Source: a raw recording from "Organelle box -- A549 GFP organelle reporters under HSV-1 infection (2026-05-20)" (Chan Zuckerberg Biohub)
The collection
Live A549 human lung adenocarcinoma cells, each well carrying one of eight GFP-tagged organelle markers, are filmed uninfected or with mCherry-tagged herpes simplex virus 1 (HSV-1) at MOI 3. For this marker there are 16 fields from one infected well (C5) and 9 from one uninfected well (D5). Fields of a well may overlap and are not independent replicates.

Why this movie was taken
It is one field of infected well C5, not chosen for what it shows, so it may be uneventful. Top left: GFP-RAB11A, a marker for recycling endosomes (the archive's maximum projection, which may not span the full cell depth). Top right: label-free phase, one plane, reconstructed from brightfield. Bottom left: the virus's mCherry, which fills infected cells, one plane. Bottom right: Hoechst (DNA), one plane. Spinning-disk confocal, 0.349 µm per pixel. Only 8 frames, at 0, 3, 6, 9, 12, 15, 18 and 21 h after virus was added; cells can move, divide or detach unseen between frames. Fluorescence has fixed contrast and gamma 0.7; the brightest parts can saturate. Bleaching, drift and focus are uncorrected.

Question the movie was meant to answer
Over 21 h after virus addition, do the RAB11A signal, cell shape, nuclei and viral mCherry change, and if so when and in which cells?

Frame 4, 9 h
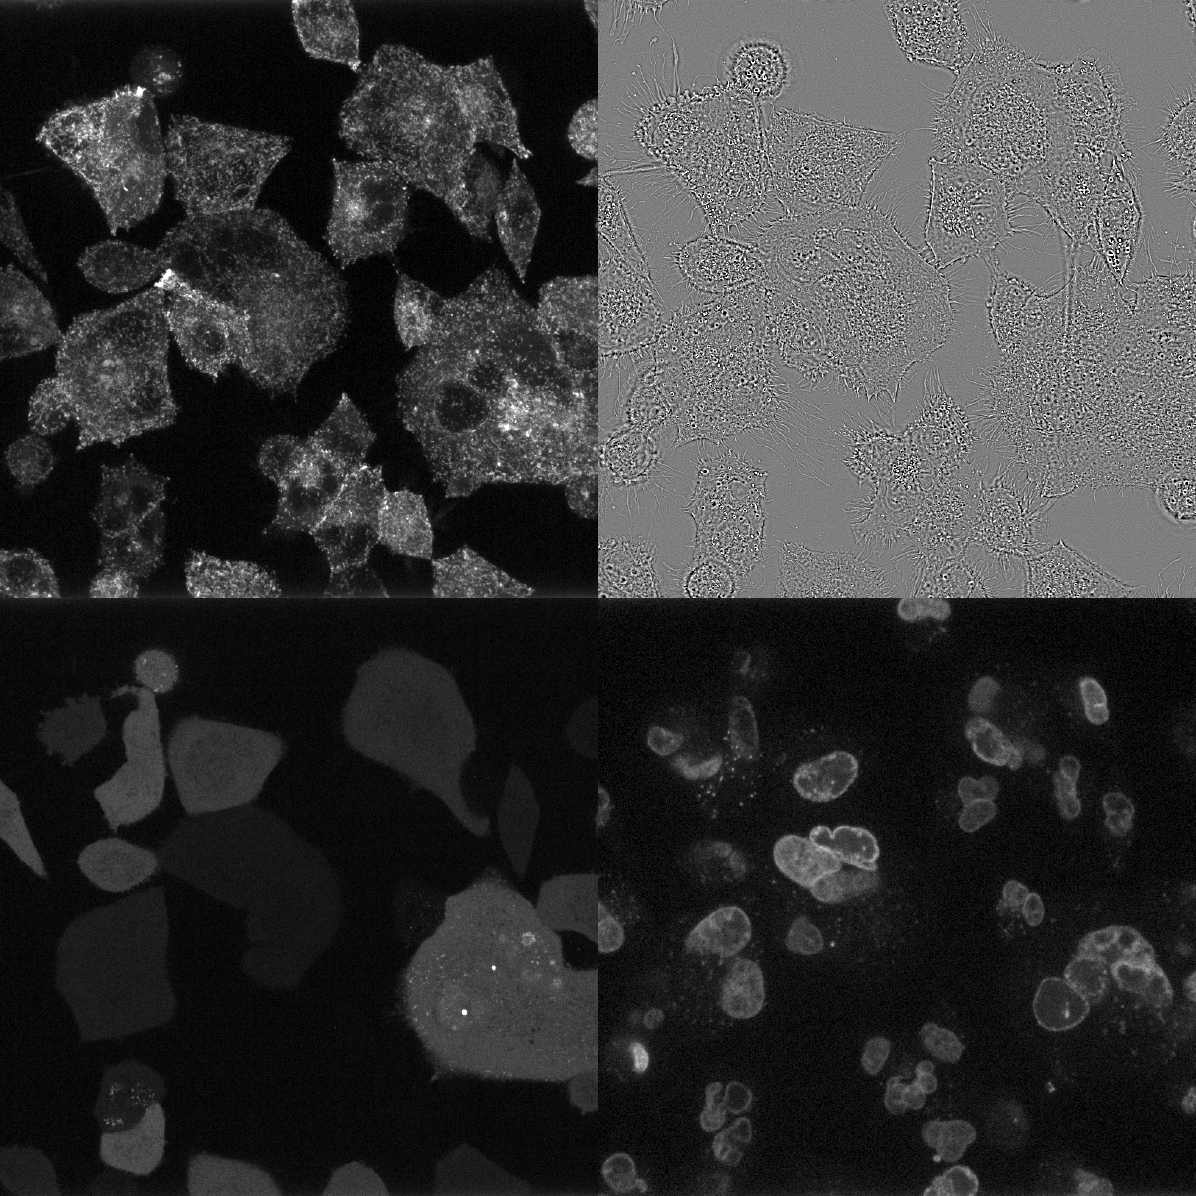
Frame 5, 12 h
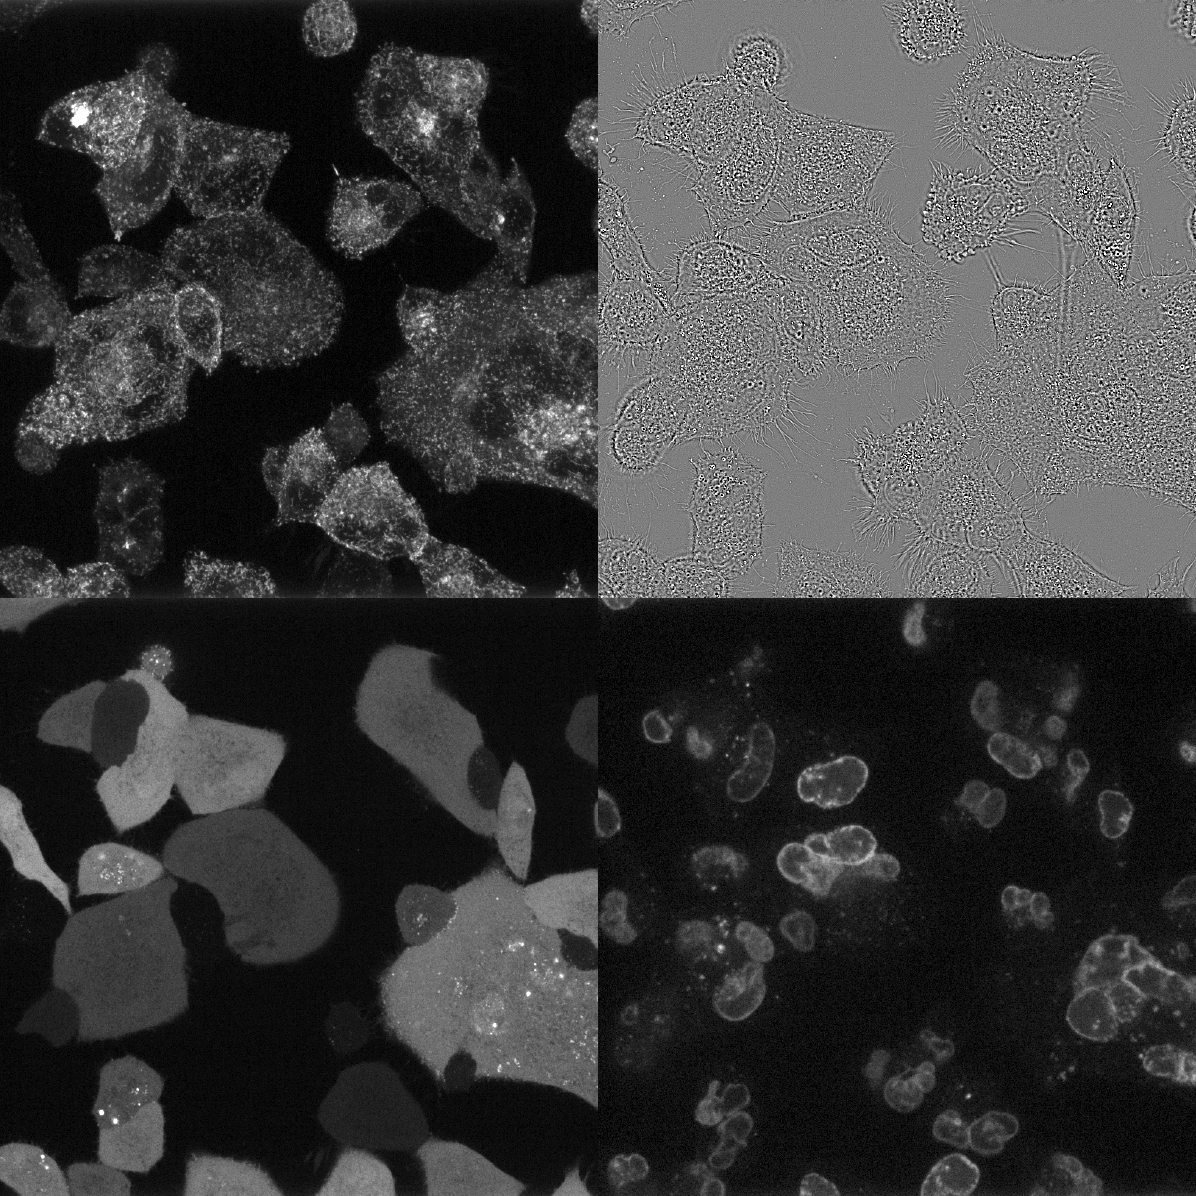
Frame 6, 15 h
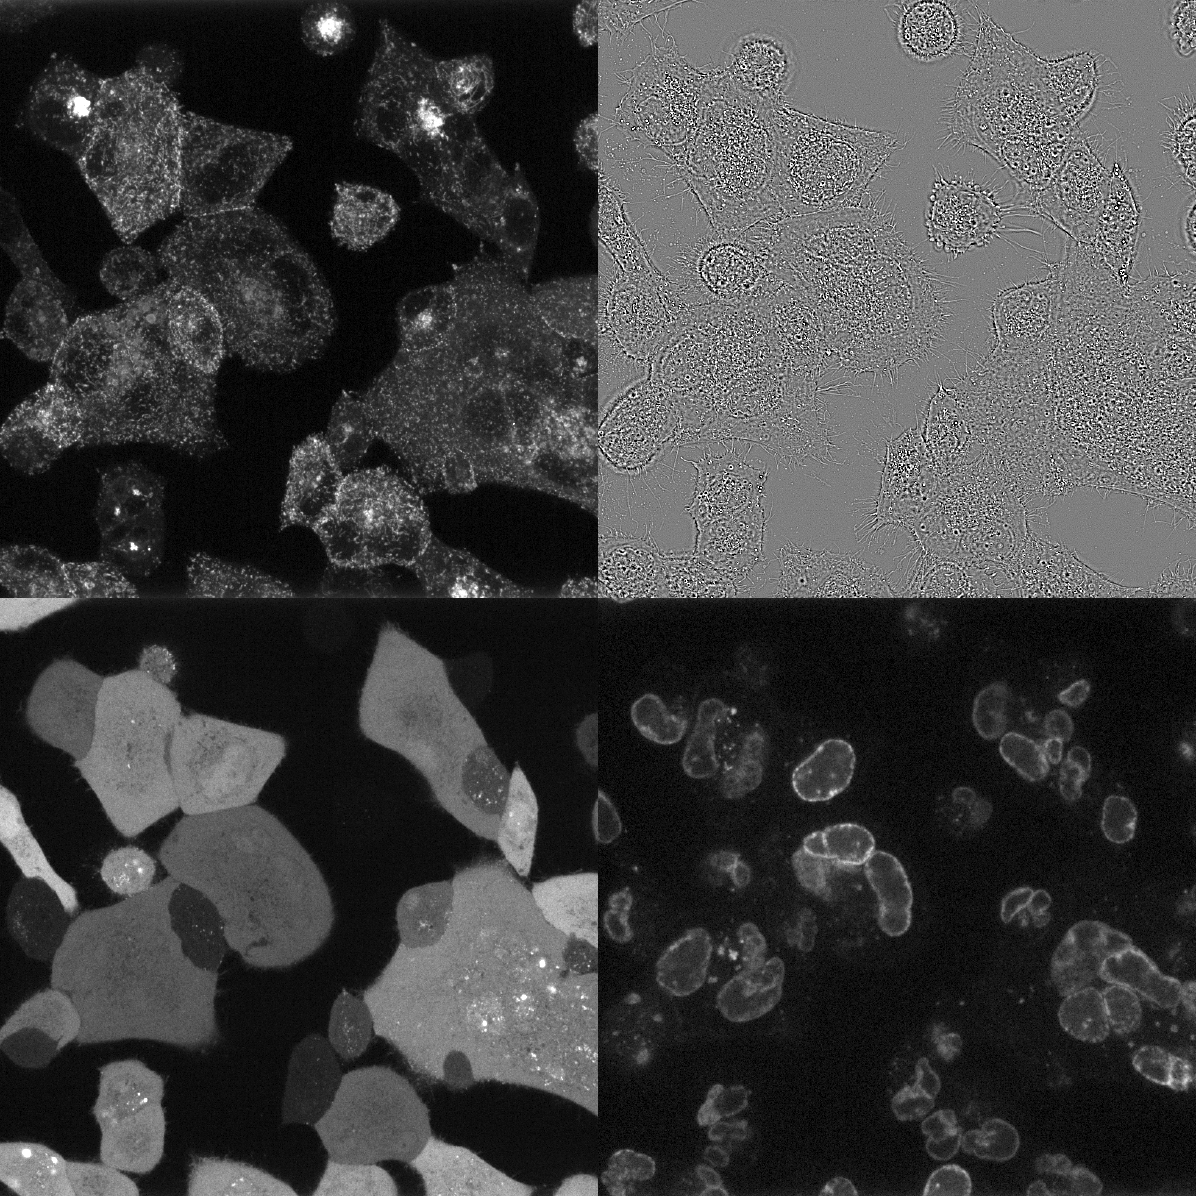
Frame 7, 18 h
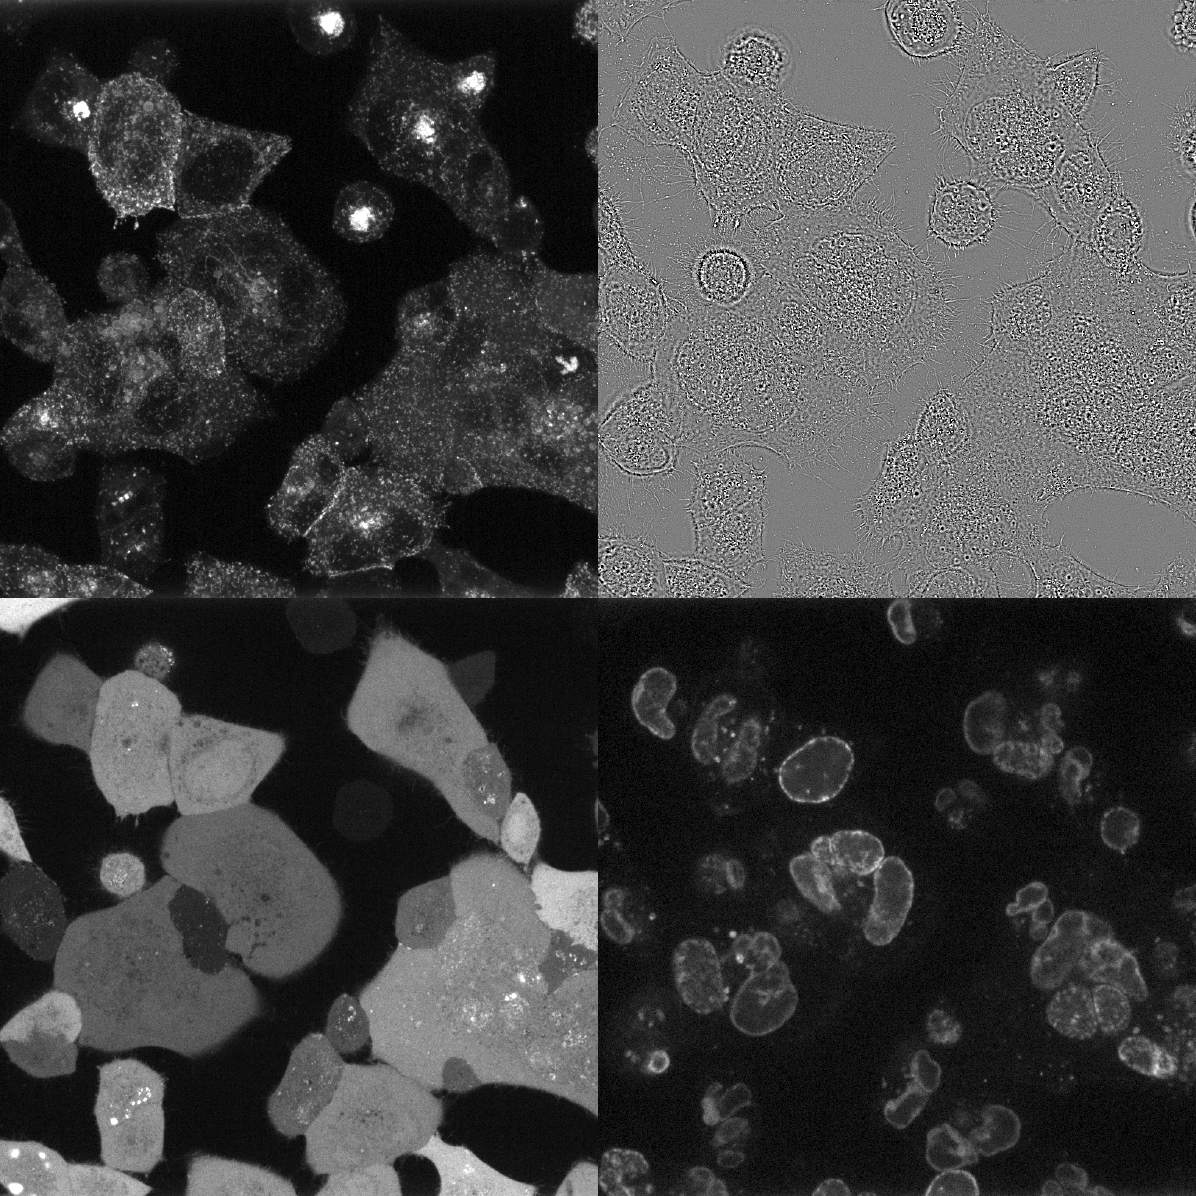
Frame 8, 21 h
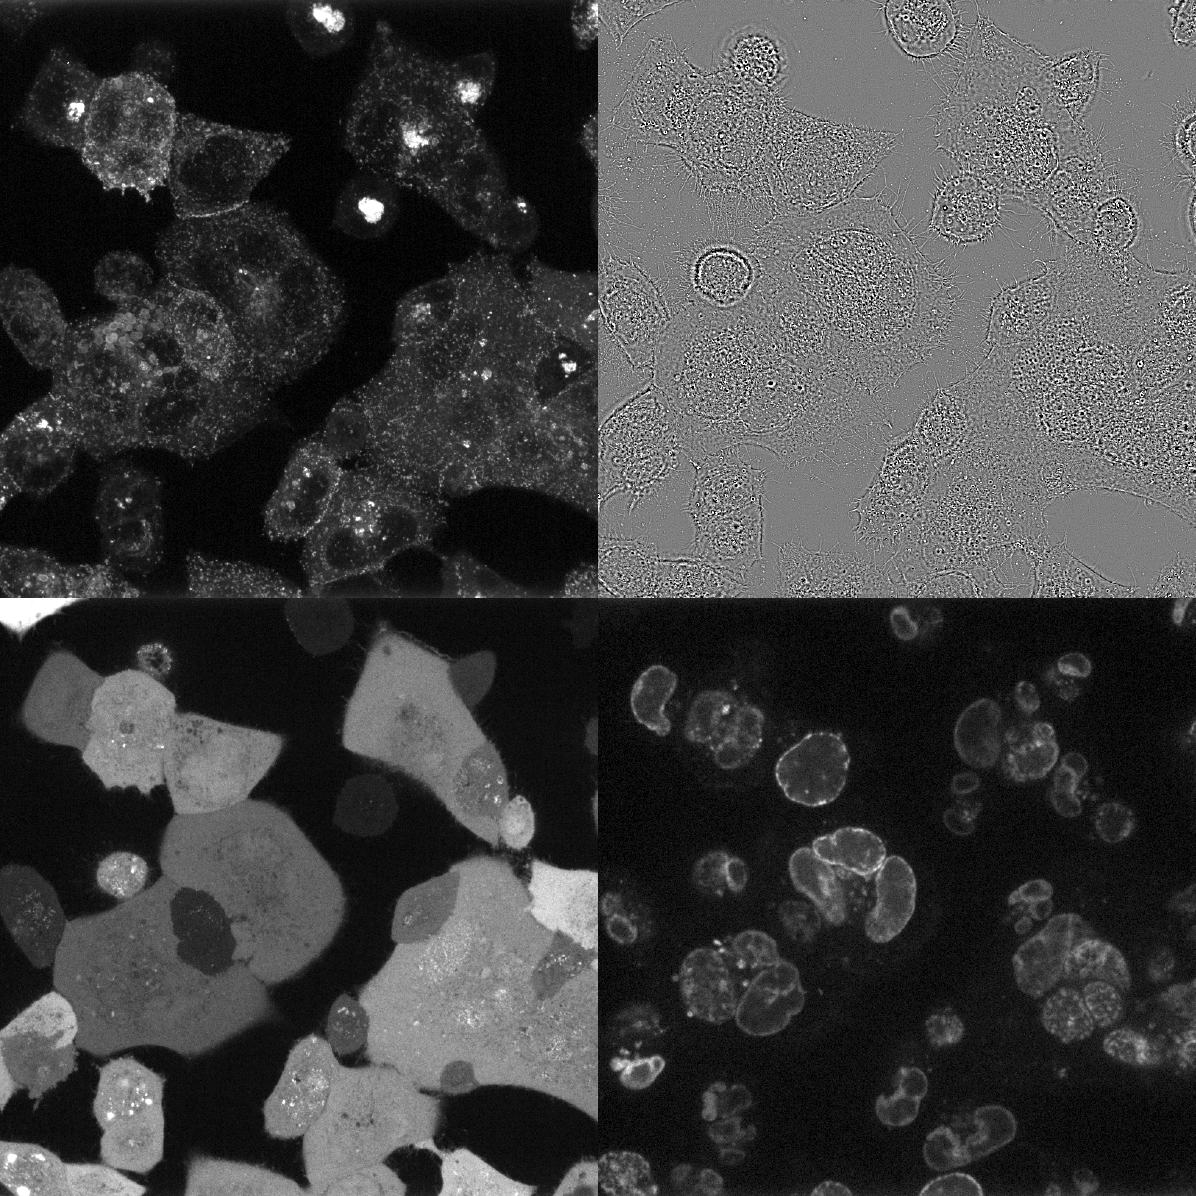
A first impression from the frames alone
Small infected cells persist as unfused islands in contact with syncytia. Seen in frames: sharp mCherry steps separate the wedged cell from both neighbours at 15, 18 and 21 h, and several smaller cells at the margin of the first syncytium keep their own mCherry level for hours, although neighbouring cells there merged by 6 h. Established: HSV-1 fusion needs gB, gD and gH/gL on one cell and a receptor on the other, and gD expression can block receptors in the same cell. Inference: cells already expressing glycoproteins may become poor fusion partners, so fusion would be favoured in an early window and islands would be late or receptor-poor cells. Apparent contact might instead be overlap at different heights.

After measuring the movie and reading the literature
Dim infected cells stay separate beside fused cells
In one herpes-infected well, 31 of 32 touching cell pairs picked for a visible difference in red viral label kept that difference for six hours, so their contents had not freely mixed; why they did not fuse is untested.

Tests this claim needs and lacks come first. The movies give no surface nectin-1, no gD, no mCherry depth and no unbiased count of contacts that do and do not fuse. The reader's own test, fusion modelled on each partner's onset, was not run because I found only one clear merger. The cause of the islands is therefore untested.

What is seen is simple. If two cells join through an open bridge, a freely moving red protein should even out. The dim cell wedged between two multinucleate cells instead keeps a flat interior and an edge of about 1.4-2.1 um at 15, 18 and 21 h, at about a third of its neighbours' level. Three small cells on the margin of the first syncytium stay at 0.31 to 0.57 of it. Across four fields of one well, 31 of 32 valid pairs, chosen for a step at 15 h, still had it at 18 and 21 h. This shows persistence in selected pairs, not how often fusion fails.

Evidence also goes the other way. About 20 of the 32 ratios drift toward equality, 11 away and one is unchanged (my count). Slow leakage or late cells catching up would both do this. Some pairs outside the tally equalise, a few still showing a border.

The readout can find a merger. A dim, GFP-rich cell beside a bright, GFP-poor one at 12 h became one evenly red body with two nuclei at 15 h. It was already mCherry-positive. A second event in field_C_5_9 is only a candidate, because a GFP line remains. With three-hour gaps and one plane, even the clear case is strong rather than proven.

These cases weaken the early-window idea but do not exclude it. One wedge cell failed to fuse while near background at 9 and 12 h, and one visibly infected cell apparently fused later. mCherry is not a measure of gD.

I favour incomplete fusion with uneven onset, at about 60%. Onset spread over three hours is published. PMC5962101, the nearest paper opened, reports little fusion by wild-type virus without salubrinal and partner preferences that vary with the mutation. The strain here is unnamed. Loss of nectin-1 from neighbours in trans is a lead only.

Could the processing make this? mCherry is a single plane, not a projection or average, so projection cannot create its steps. A single plane can hide overlap and add haze. GFP is a maximum projection, so apparent contact at 9-12 h and the mixed GFP of the merger could partly be overlap. What remains new is only an hours-long view of unmixed cells beside syncytia in one well.

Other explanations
1) Reader's idea: cells already making glycoproteins are poor partners, so fusion is early (about 15%). For: new gD clears nectin-1 from infected keratinocytes by 8 h (PMC10950026). Against: 1 mCherry-positive cell appears to merge at 12-15 h; 1 wedge cell did not fuse while mCherry was at or near background. mCherry is not gD, so neither count excludes it. 2) gD on the syncytium strips nectin-1 from late neighbours in trans (about 7%). For: shown for gD-transfected keratinocytes in PMC10950026; fits the 1 wedge. Against: no receptor data; the 1 merger of a late cell. 3) Overlap at different heights, little true contact (about 10% as the main reason for non-fusion). For: mCherry and DNA are single planes; a narrow gap between bright cells reads 105, so part of the wedge's 141-180 may be haze. Against haze alone: wedge rose about 9-fold from 12 to 15 h while neighbours rose 1.5-2.1-fold, flat interior, own puncta. Overlap cannot be tested here. 4) Narrow or slow fusion pores. For: 20 of 32 ratios move toward 1. Against: 11 of 32 move away, and the wedge is flat by region median. Catch-up expression explains the drift equally well; not excluded. 5) Saturation, bleaching or drift: rejected as the cause of sharp steps that follow cell outlines over three frames.

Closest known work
PMC5962101 (opened, passages) is nearest: wild-type HSV-1 fuses Vero cells little without salubrinal; salubrinal-driven and gKsyn fusion favour infected partners, gBsyn favours uninfected ones. Same: fusion is partial and depends on partner state. Differs: no unfused cells followed beside syncytia. PMC10950026 (opened, passages): gD removes nectin-1 in cis and in trans; tests superinfection, not cell fusion. PMC4810564 (opened, passages): superinfection exclusion with fluorescent viruses; virion entry, not syncytia. PMC5671993 (opened, passages): mCherry onset differs by over 3 h between cells; no fusion. PMC8472851 (not opened): review of HSV-1 fusion glycoproteins. Left as new: only the hours-long view of unmixed cells beside A549 syncytia, without a mechanism.

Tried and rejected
Watershed contact counts included halos and joined distinct cells; not used. The first pair list had misplaced points and was pruned. The first wedge profile failed and was redone. Left versus central syncytium fusion could not be judged, as their levels are too close (477, 523 at 21 h). No onset model: too few mergers. My earlier statements that ratios mostly do not converge and that most contacts stay unfused are withdrawn.

